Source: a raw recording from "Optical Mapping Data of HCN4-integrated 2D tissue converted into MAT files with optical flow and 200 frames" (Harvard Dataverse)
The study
The authors filmed cultured 2D cardiac tissue, described as HCN4-integrated (HCN4 is a pacemaker channel), with a high-speed camera and computed optical flow (not shown here). The project README lists neonatal rat ventricular cardiomyocytes and calcium imaging; both are inferred to apply.

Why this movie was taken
It is one of 25 recordings in the collection, not chosen for its content; code 1 is undocumented (perhaps dish or camera position), and many recordings sharing a code appear to be repeats of one tissue. Single grey panel: brighter means higher intracellular calcium (inferred), on a fixed contrast of -0.4 to 1.4 normalised units. It shows change over time, not anatomy or single cells. The baseline was removed, apparently by a temporal high-pass filter, so darkening after a bright phase and slow recovery can be artefacts; dark grey can be resting tissue or no tissue. A 3 x 3 pixel spatial filter is listed. The 300 frames are averaged pairs from stored frames 201-800 of 4000; 164 x 164 px enlarged 2x. Frame rate, scale, indicator, HCN4 cell location and any pacing or drug are unknown.

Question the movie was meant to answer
How does the calcium signal vary across the tissue and over time?

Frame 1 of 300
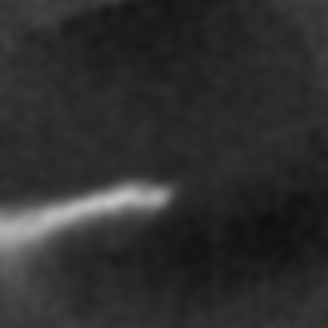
The tissue is a sheet of heart muscle cells, listed as neonatal rat ventricular cardiomyocytes, which gap junctions normally couple into one electrical network. In such cells, each action potential opens L-type calcium channels, and that entry triggers a larger release from the sarcoplasmic reticulum. SERCA and the sodium-calcium exchanger then clear the calcium while the membrane recovers from refractoriness. Current passed to neighbours repeats the cycle, so the calcium signal usually marks a travelling wave of excitation. HCN4 carries the pacemaker "funny" current and could help some cells fire spontaneously, but where it is expressed here is unknown. The recording tests where activity arises, how it spreads and whether it repeats.

At this moment only a narrow strip of tissue has raised calcium, reaching in from one side and ending abruptly near the middle of the sheet, while the rest is near baseline, either resting or recovering. A wave with a free end like this can curl around its tip and become a spiral, or re-entrant, wave. It could equally be a front stopped by refractory or poorly coupled cells, or activity confined to a conducting strand. The softer fall-off on the lower flank may be decaying calcium, which would put the leading edge on the upper side, but a single frame cannot establish direction.

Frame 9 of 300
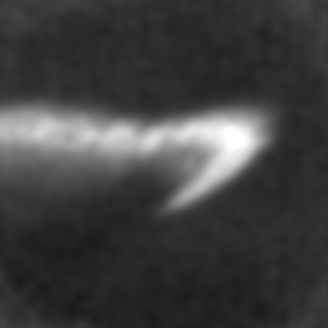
The excitation wave is advancing and its free end is curling, which favours the re-entrant reading over a stopped front or a fixed strand. The main front has swept upward through quiescent tissue, leaving softly fading calcium below it. This confirms the leading edge suggested earlier, with SERCA and the exchanger probably clearing calcium behind.

Beyond the old free end, cells were excitable after all: the wave spread sideways into them, then turned downward and back, forming a hook whose inner end remains near the original break. This is a clockwise turn, but not yet a complete circuit. The hook's lower arm is narrow, probably because the sharply curved front spreads its current over more resting cells and conducts slowly there; a local difference in coupling could do the same. Cells at the bend show the strongest calcium signal, perhaps because longer rest refilled their stores, although normalisation could exaggerate this.

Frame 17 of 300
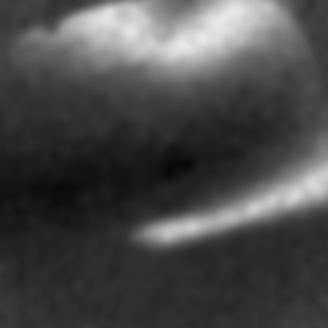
The wave has separated into two fronts because the bend joining them ran out of tissue. As the bend reached the side of the sheet, calcium rose up to a sharp curved limit, probably the culture's rim, then faded there. With no resting cells beyond to excite, that segment died out. The upper front has nearly finished too, its flanks reaching the far rim while cells in a central notch lag behind.

The lower arm survives and sweeps downward as a thin front. Its outer part swings clockwise quickly, while its inner end creeps outward along an oblique path. This strengthens the re-entrant reading, although the circuit is still incomplete. The arm covers only about half the ground of the upper front and stays narrow even as it straightens, so curvature alone no longer explains it. These cells may have recovered for less time, or conduct less well. The strongest calcium passed from cell to cell with the bend rather than staying in one small group. One passage cannot show whether turning causes the strong signal or the bend simply crossed tissue that always responds strongly. The darkest tissue behind may partly reflect baseline filtering.

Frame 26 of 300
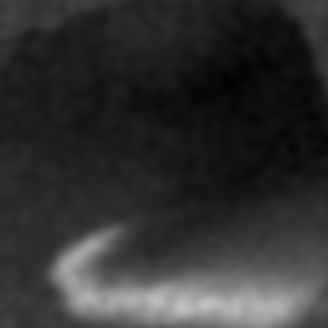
The surviving arm is now turning back on itself around its inner end, strengthening the case for clockwise re-entry, although the circuit is not yet closed. Cells just beyond that end fired first as a small bulge, which lengthened into a thin limb heading outward and up toward tissue the first wave excited. Its innermost point stays near the previous free end, suggesting a pivot. Whether those cells have regained enough sodium and calcium channel availability to fire again will decide if the loop completes.

Meanwhile the lower front swept on toward the bottom of the sheet and broadened, so its earlier narrowness was not fixed; it probably reached better-rested or better-coupled cells and conducts faster there. The new limb stays thin and weaker, as expected of a sharply curved front in partly recovered tissue.

Above, the flanks closed the lagging notch and calcium faded at the edge of view. The fronts may have died there by meeting each other's refractory cells or the rim, but excitable tissue continues out of sight at that point, so their end was not seen. The darkened tissue now outlines a curved edge against unchanging grey, supporting the rim interpretation, though filtering may deepen that contrast.

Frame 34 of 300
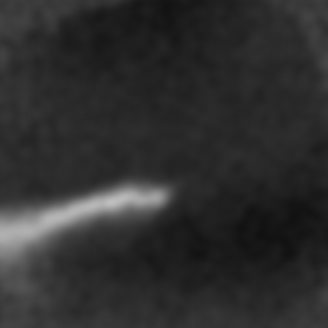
The wave has essentially completed one clockwise circuit, so cells in the path of the first front are firing again from the same rotating activity. A strip with raised calcium again reaches in from the side and ends near the middle of the sheet, with a sharp upper front and softer calcium decay below, much as in the opening frame. About 33 frames separate the two, a first estimate of the period; one return cannot show that the rotation is stable.

The bend swept outward to the edge of view, and the lower front left through the bottom as calcium decayed behind it; whether it died there is unknown. The remaining limb straightened and strengthened, consistent with less curvature and better-recovered cells ahead.

Its free end stayed almost still until about frame 28 while the limb unfolded, then moved inward and upward at a steady pace, so the tip pauses and then travels rather than turning on one point. It is probably following a line of recovering tissue, held back on its far side by more recently excited cells, although fixed poor coupling could also guide it.

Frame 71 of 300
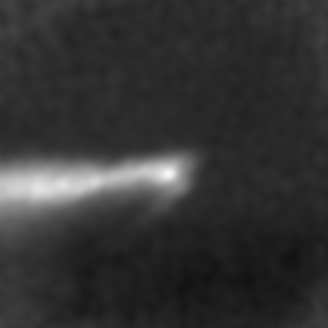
The wave has gone round a second clockwise circuit and is starting a third, so the re-entry is sustaining itself. Each pass repeats the same sequence: upward front, hook at the side, downward arm, then return limb. The rotor is now almost four frames past the stage seen at frame 34, its tip just starting to hook, so the period remains about 33 frames. No separate focus appears, so this activity needs no HCN4-driven pacemaker, although one could have started it.

The pivot is better described as an oblique line than a point. The wave's inner end runs down one side as the arm descends and back up the other as the limb returns, and the two sides fire roughly half a period apart. Cells on the line itself give only weak rises, in places two per circuit, as if each pass reached them without crossing. In HL1-6 monolayers, thin functional block lines also contained cells with calcium rises at twice the rotation rate [PMC6004038]. Refractoriness probably blocks the line here, though poor coupling or a scar-like gap could anchor it. The strongest calcium again lies at this turn, but the opposite turn, from arm to return limb, was much weaker, so turning alone does not produce a strong signal. The upper flanks again converged late at the notch, suggesting a repeatable effect of geometry or conduction there.

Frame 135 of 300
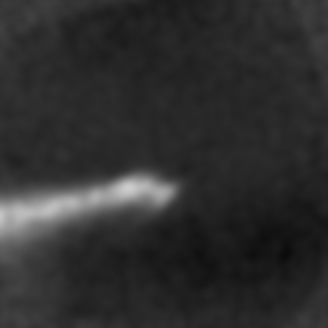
The rotor has completed almost two more clockwise circuits, with little visible change in period, path or strength. The current frame falls just short of the stage at frame 71, as a steady period of about 33 frames predicts. At the same stage one turn apart, even the small kink at the wave's tip recurs in the same place.

Little drift is apparent, so the same cells seem to form the oblique line of block each time. This modestly favours anchoring by a fixed feature, such as poor coupling or fibre alignment, although a purely functional core can also stay put.

Matched successive beats are similarly strong, with no obvious alternans, suggesting that cells clear calcium and reload their stores adequately at this rate. Tissue ahead of the return limb is again near baseline, consistent with an excitable gap, although filtering makes that recovery uncertain. The upward front still outruns the downward arm, so conduction appears persistently uneven around the loop.

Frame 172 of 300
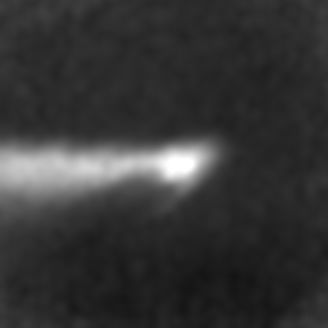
The rotor has completed just over one more clockwise circuit without visible drift, so the re-entry remains stable. The wave now lies almost four frames beyond the stage at frame 135, as expected from a period of about 33 frames, and calcium again lingered late at the upper notch.

As the return limb became the upward front, it swung like a spoke: cells farther from the pivot were recruited over a greater distance in the same time. The calcium band is also wider there, as expected because its width reflects conduction speed multiplied by calcium-transient duration. Beside the pivot, conduction is only about a third as fast as in the outer front, while the local transients are no shorter. Slow conduction, rather than brief calcium release, therefore makes the inner limb narrow.

Cells at the new turn show a compact, intense calcium rise, while a faint tail runs back along the line of block. The tail cells may be only partly recovered, releasing less calcium, or just beginning their transients. The intense patch lies where it did one circuit earlier. Widely separated sites are re-excited at the same interval, so a longer wait between beats does not explain it. Neighbouring cells peaking together, a larger local transient, or the signal's normalisation could.

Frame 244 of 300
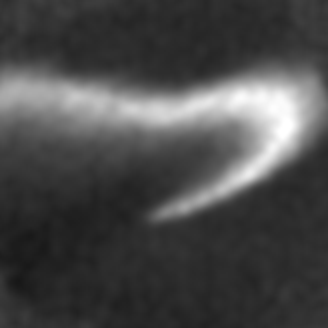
The rotor remains stable: it has completed two more clockwise circuits plus a little, and the hook is again opening outward. One turn (33 frames) apart, the wave has nearly the same shape, position and strength, so the same cells are still being re-excited without obvious drift or alternans.

The upper notch now looks like an inherited lag, rather than one arising only at the rim. The upward front was straight at about frame 238, as it began to turn. Over the next six frames its flank surged ahead and the bend widened, while cells between them, above the turning point, covered about three-quarters of the flank's distance, leaving a dent that persisted toward the rim. Current converging into a dent normally helps it catch up, so those cells probably conduct more slowly.

The wave's end crept along the line of block on the return, but the bend accelerated outward once clear of it, roughly doubling its pace, probably as its curvature eased and it met better-rested cells.

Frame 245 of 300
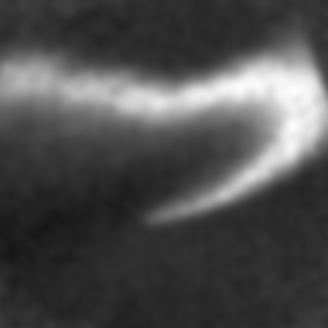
The bend of the rotor has now reached the side rim, so the wave is about to divide into separate upward and downward fronts, as it did in the first circuit. Cells at the rim that were only beginning to raise calcium are near peak one frame later, up to a sharp oblique boundary, so the rise is fast compared with the slower decay inside the hook. The cells that were brightest just inside the bend have dimmed slightly, while those around them have caught up. This broad plateau favours many cells peaking nearly together over one exceptional patch.

A faint early rise runs ahead along the rim, about twice as far as the rest of the upper front advanced. An oblique front sweeps along a boundary faster than it moves through tissue, and edge cells also lose less current to resting neighbours; either could contribute. The dent persists, while the lower arm advances little near its inner end, which stays beside the line of block.

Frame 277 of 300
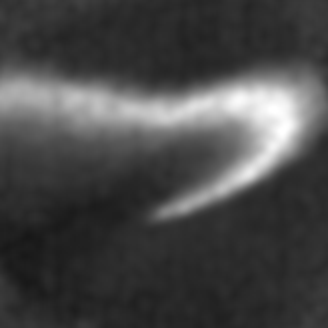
The rotor has made almost one more full clockwise circuit and is again within a frame of the bend meeting the rim, as a period of about 33 frames predicts. Path and strength are little changed, so the same loop still captures the tissue.

The cycle time is spent unevenly. The arm descended for about seven frames before a return limb budded from its inner end. That thin limb then needed roughly 17 more, about half the circuit, to regain the far end of the block line. The bend crossed from there to near the rim in about eight. Slow conduction beside the block probably sets much of the period, giving cells time to recover ahead of the wave.

The faint tail behind the intense patch at the turn, left open earlier, lay where the lower arm then formed. This favours cells just beginning their transients over weak, partly recovered ones, although slow recovery could still delay them.

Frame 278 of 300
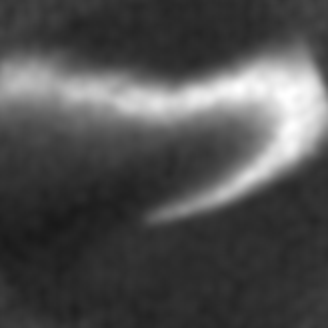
The rotor has brought its bend to the side rim again, exactly 33 frames after it did so at frame 245, so both the period and the path are holding. Rim cells that had only a weak calcium rise one frame ago are now near peak, and they stop at the same sharp oblique limit as one turn earlier. A repeated fixed limit fits a real tissue edge, or permanently uncoupled cells, better than a refractory border, which would tend to shift.

The early rise beside the rim has also recurred, so it is a feature of this site rather than a chance event. It runs farther upward than downward, consistent with the faster upper conduction seen elsewhere, although the rim's slant could contribute.

The central dent again advances less than its flanks. The lower arm creeps and its inner end stays by the block line, weaker than the bend, probably through slow, poorly supported conduction there.

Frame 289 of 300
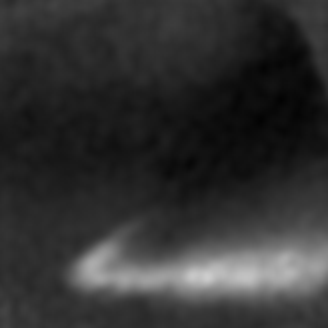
The rotor has begun its next clockwise turn after its two fronts separated again at the side rim. The upper front faded at the rim and the edge of view, with calcium lasting longest at the central notch. The lower arm kept the circuit alive, and its outer part descended roughly twice as far as its inner end, again like a spoke.

Cells just beyond the inner end fired first as a small bulge, which grew into a limb as the corner moved outward and down. This is two to three frames short of the stage seen at frame 26, nearly eight periods earlier, so the turn is on schedule. The limb's inner end lies close to where the arm's end was at frame 278, probably because cells beyond it fired too recently to respond, or couple poorly.

Rim cells fell from near peak to near baseline within about four to five frames, a small part of the cycle. Rapid clearance would leave a long interval for recovery, although filtering may shorten the apparent decay and deepen the darkness, and calcium does not directly report refractoriness.

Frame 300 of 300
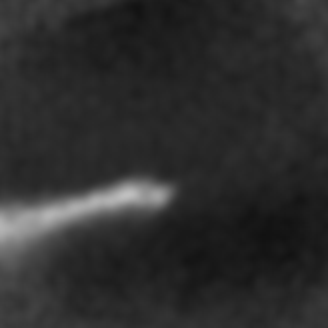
The rotor has just completed its ninth clockwise circuit as the recording ends, with one re-entrant wave still driving all the activity in view. The lower front left through the bottom and the bend moved out of view, leaving the return limb advancing upward into cells near baseline. Its shape closely matches the opening frame, nine periods earlier at about 33.2 frames each, and a small kink appears again at the tip. This supports a stable path, perhaps guided by a fixed feature.

The tip again paused and then travelled, as on the first circuit. It stayed almost still until about frame 293 while the limb straightened, then moved inward along the block line as its faint, tapered end became bright and blunt. The recurrence at the same stage shows that the pause belongs to the loop. Cells ahead had probably been too refractory, or the curved front too weak to excite them.

Stable re-entry explains the recorded rhythm; whether HCN4 helped to start it remains untested.

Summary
In a coupled heart-cell sheet, each action potential normally triggers calcium entry and store release, while gap-junction current excites neighbours. Here one wave with a free end circulated clockwise as a stable rotor. It was already running at frame 1 and completed nine circuits by frame 300. Those frames nearly match, and successive passes are evenly spaced at 33.1 to 33.3 frames.

Each circuit repeated one sequence. In the first, the end hooked around an oblique line of block by frame 9, and the bend reached the side rim and split by frame 17. The upper front then faded at the rim and the edge of view while the lower arm survived. It turned back by frame 26 and returned by about frame 34. Calcium fell between passes, probably through SERCA and sodium-calcium exchange, as cells regained excitability. The next return limb found them ready, so re-entry sustained itself without drift or alternans. Peak signal declined smoothly by about 5% over the movie, which could be dye loss or a real change.

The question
The movie answers the descriptive question clearly for the visible field: calcium varies as one rotating wave, not as a uniform beat or scattered foci; no separate focus arises in any frame. Frames 1, 9, 17, 26 and 34 show one circuit; frames 245 and 278, and frames 1 and 300, show its repetition. Spatial variation is consistent: a strong signal from the inward turn to the side rim, thin inner limbs, slow spread beside the block (about a third of the outer speed) and a lagging upper notch.

It answers the mechanism only partly. The start was not recorded, and HCN4's role is untested. Without scale or frame rate, speed and period lack physical units. Filtering limits the reading of resting calcium, and calcium does not measure refractoriness directly.

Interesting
1. The line of block stays in place for nine circuits, and its cells give only weak rises, in places two per circuit. A functional block line could do this: in HL1-6 monolayers, such lines held cells with calcium rises at twice the rotation rate [PMC6004038]. In two other recordings of this dataset (1217 and 1233), whose tissue outlines match each other, the weak line lies in different places, so there it is not a permanent gap. Here a fixed gap, poor coupling or fibre alignment may still anchor the rotor (low to moderate confidence). Map voltage, then stain connexin-43 and actin, or terminate and re-induce re-entry.

2. Cells at the inward turn and on to the side rim give the strongest signal in all nine passes, yet the opposite turn is weak, so turning alone does not explain it. Widely separated sites share one period, which argues against longer rest between beats. Local differences in calcium release, synchronous firing or normalisation could contribute. The later darkening scales with the peak almost everywhere, at about a quarter of its height, as a filter would produce. Compare with paced plane waves, use ratiometric calcium and caffeine-test the stores.

3. The thin return limb takes about half of each cycle, and on every circuit its tip pauses before travelling inward (until about frame 28 on the first and 293 on the last). Slow conduction there may set the period and preserve an excitable gap (moderate confidence). Test with timed stimuli around the loop, and by altering coupling or sodium current.

